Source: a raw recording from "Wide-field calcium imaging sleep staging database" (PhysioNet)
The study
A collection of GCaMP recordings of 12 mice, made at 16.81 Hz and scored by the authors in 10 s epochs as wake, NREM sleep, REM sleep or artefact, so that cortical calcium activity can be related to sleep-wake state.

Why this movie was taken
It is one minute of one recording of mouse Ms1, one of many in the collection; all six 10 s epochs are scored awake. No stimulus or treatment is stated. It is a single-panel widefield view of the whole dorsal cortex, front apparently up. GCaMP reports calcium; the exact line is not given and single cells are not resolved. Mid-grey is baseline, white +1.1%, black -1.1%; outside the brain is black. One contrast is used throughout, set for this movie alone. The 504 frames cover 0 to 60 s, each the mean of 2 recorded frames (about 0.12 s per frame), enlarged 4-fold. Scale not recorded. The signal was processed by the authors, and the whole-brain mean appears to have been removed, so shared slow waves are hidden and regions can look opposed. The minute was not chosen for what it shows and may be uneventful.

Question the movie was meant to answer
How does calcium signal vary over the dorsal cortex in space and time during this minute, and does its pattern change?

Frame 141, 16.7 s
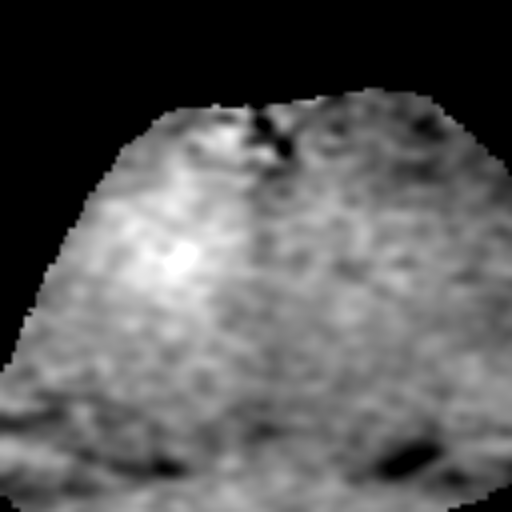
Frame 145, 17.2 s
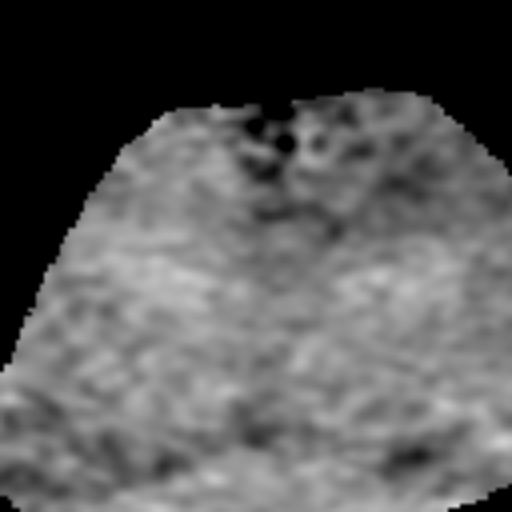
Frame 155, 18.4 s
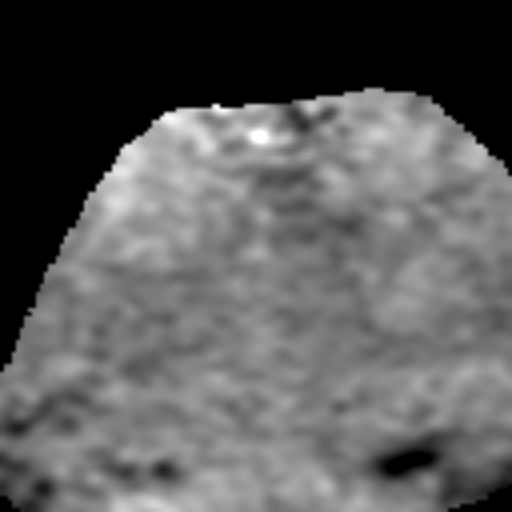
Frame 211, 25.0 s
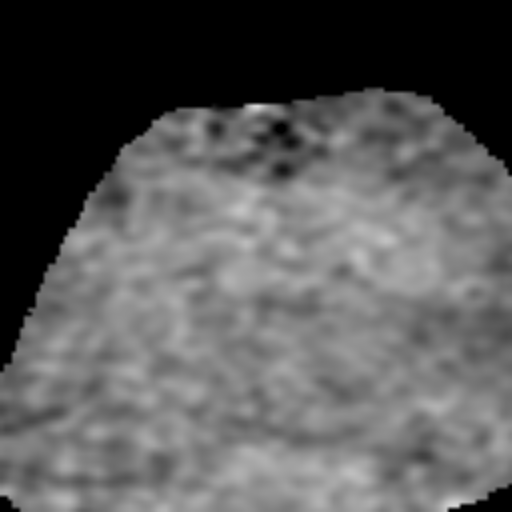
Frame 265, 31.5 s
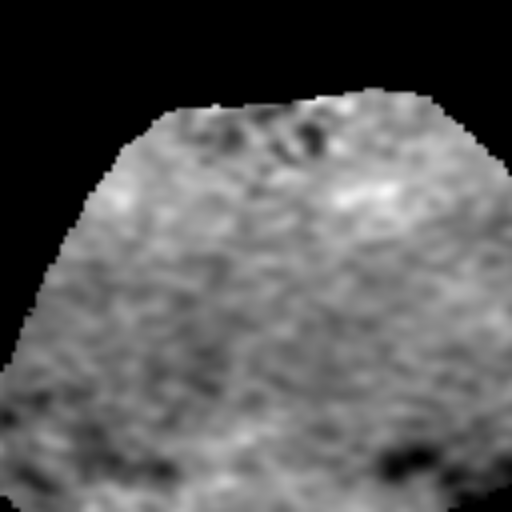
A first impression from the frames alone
Frontal activity on one side appears shortly before sensorimotor activity in the other hemisphere, in four episodes. Seen: frontal cortex opposite the burst hemisphere is raised before 16.7 s and falls as the burst begins. It is broadly active at 38.6 s and gone as the opposite sensorimotor cortex rises by 39.2 s. It is raised at 41.7-42.7 s before the central rise near 43.3 s. It starts first, faintly, near 47.4 s, before the burst hemisphere dominates at 48.4-49.1 s. The notes describe these one at a time and stress same-side frontal-to-central order, not this repeated crossed order. Known: frontal motor areas are linked across the callosum and can be active before movement. Inference: one frontal field may take part in preparation and hand over to opposite sensorimotor cortex. Limits: there are only four episodes, chosen after viewing; frontal cortex of the burst hemisphere also rose before 16.7 s; and frontal rises at 31.5 and 55.2 s had no comparable burst after them.

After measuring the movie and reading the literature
Crossed frontal lead: weak at best
In one awake mouse, right frontal cortex was bright shortly before some flashes in left sensorimotor cortex, but only one of the four described episodes was cleanly crossed and only 5 of 10 flashes in three other minutes were preceded by it, leaving a weak statistical time order between the hemispheres whose cause is untested.

Tests that could not be run come first: behaviour, unilateral silencing, native-rate data and data without mean removal are unavailable, so preparation and handover are untested. The burst-level test that could be run came out against the claim.

In this awake minute the strong bursts lie in left sensorimotor cortex of the image. Right frontal cortex is above baseline before all four described episodes, but only one of four, at 38.6 s, is cleanly crossed. At 16.7 s the burst-side front is brighter; at 42 and 47 s the right front starts first and the left joins; the 43.3 s rise is too small to count as a burst. Three detected bursts do not exceed time-shifted controls (p=0.08 crossed, 0.13 same-side).

Three more awake minutes of the same mouse share the same field of view. Right frontal cortex was raised before 5 of 10 left bursts and left frontal before 0 of 8 right bursts. Opposite bursts followed 6 of 39 right and 7 of 47 left frontal peaks, as expected by chance. The crossed sequence is therefore not a dependable feature of bursts.

One measurement goes against dismissal. The right-left frontal difference leads the left-right sensorimotor difference more than it follows it in 4 of 4 movies, and this exceeds surrogates with zero-lag coupling even without detrending (joint p=0.007 or below). Frontal history improves held-out prediction in 3 of 4 movies, by at most 3%. But the undetrended correlations are small (-0.01 to 0.14), the lag window was chosen after viewing, the difference mixes four region pairs, and one other mouse lacks it while another is borderline.

What is plain at single bursts is a right frontal drop, in 11 of 13 left bursts, larger than the left frontal change in 12 of 13. Its largest cases coincide with artefact at the posterior rim; 6 of 8 quiet-rim bursts still show it, smaller. Isolated right bursts are too few (5) to say whether the drop is crossed.

Could processing have produced it? Whole-brain mean removal can create opposed fronts and backs, and could contribute to the drop, though additive removal cannot create a left-right difference. Detrending affects the lag size, which is why unfiltered results are given. Averaging pairs of frames limits timing to 0.12 s, well below the 1-2 s lag. Choosing one minute and four episodes after viewing could produce the apparent repetition.

Motor and limb cortex rising 1-2 s before spontaneous limb movement is known (PMC9671502). Only the weak inter-hemisphere lag would be new, in one mouse.

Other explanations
1. Weak real crossed lead (about 20%). For: lag correlation of RF-LF with LS-RS at 0.95-1.9 s is 0.25, 0.10, 0.05, 0.24 at 12 s high-pass and 0.24, 0.23, 0.14, 0.21 at 6 s (0 of 500 shifts each; others-only p=0.010 and 0 of 500; anterior frontal ROIs others-only 0 of 500). Against a surrogate keeping zero-lag coupling, joint p is 0.007 or less and others-only 0.002-0.024 at every filter; adding frontal history improves held-out prediction in 3 of 4 movies, by 0.6-3.0%, and worsens fc5. Dropping the two largest bursts leaves 0.20 in the main movie. Against: undetrended correlations are only -0.01, 0.09, 0.02, 0.14 (less negative than the surrogate rather than clearly positive); circular-shift p=0.16 undetrended and others-only 0.13 at 20 s; direct RF to LS others-only p=0.12, LF to RS p=0.13; window picked after seeing the curves. Four pairs are mixed in the difference, so it does not identify RF driving LS.
2. Slow post-burst frontal drop, vascular or movement-related, creating the time asymmetry (about 10%). For: RF stays low 0.7-1.4 s after bursts (-1.04 SD), rim artefact. Against: the positive-lag side alone also exceeds its surrogate.
3. Bilateral preparation before movement (about 10%). For: LF is raised too near 16, 42.7 and 48 s. Against: opposite bursts follow 6 of 39 RF and 7 of 47 LF peaks, chance 5.0 and 5.8; same-side 4 and 6.

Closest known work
Nearest opened: PMC9671502 (passages). Widefield calcium in self-initiating mice; right-hemisphere motor and upper-limb cortex rise about 1-2 s before left-limb movement, and motor cortex is inhibited from about 5 s before lever pulls. Same: cortical changes 1-2 s before spontaneous events. Differs: aligned to filmed movement; no crossed frontal-to-opposite-sensorimotor order in the passages read. What would be left as new is only the weak between-hemisphere lag.
PMC12871110 (opened, passages): spontaneous forepaw movement, cortical activity correlates with behaviour in the second before onset; genotype study; crossed order not seen in the passages.
PMC10986998 (opened, passages): somatosensory limb areas best classify behaviour; makes a movement link plausible, does not test this.
PMC8285666 (not opened): task-evoked secondary motor excitation with orofacial sensorimotor reduction; not spontaneous.
PMC4923135 (not opened): global signal regression may introduce spurious negative correlations; relevant to the drop.

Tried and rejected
Burst-triggered pre-window averages and frontal-peak-triggered counts: negative outside the main movie. Pairwise lags: RF to LS joint p=0.02 with the main movie, 0.12 without; other pairs null. Undetrended pre-burst RF-LF differences range from -1.94 or lower to +1.41 SD with mixed sign. My earlier statement that the hemisphere lag vanishes without detrending is withdrawn: circular shifts ignore the strong zero-lag coupling, and the stricter surrogate gives p=0.007. My earlier statement that the frontal drop is right-sided for both burst sides is withdrawn: most RS bursts overlapped LS bursts. The event tests can detect an effect, since they find the frontal drop. Could not run: restoring the global mean, native rate, limb video, silencing, all waking recordings.

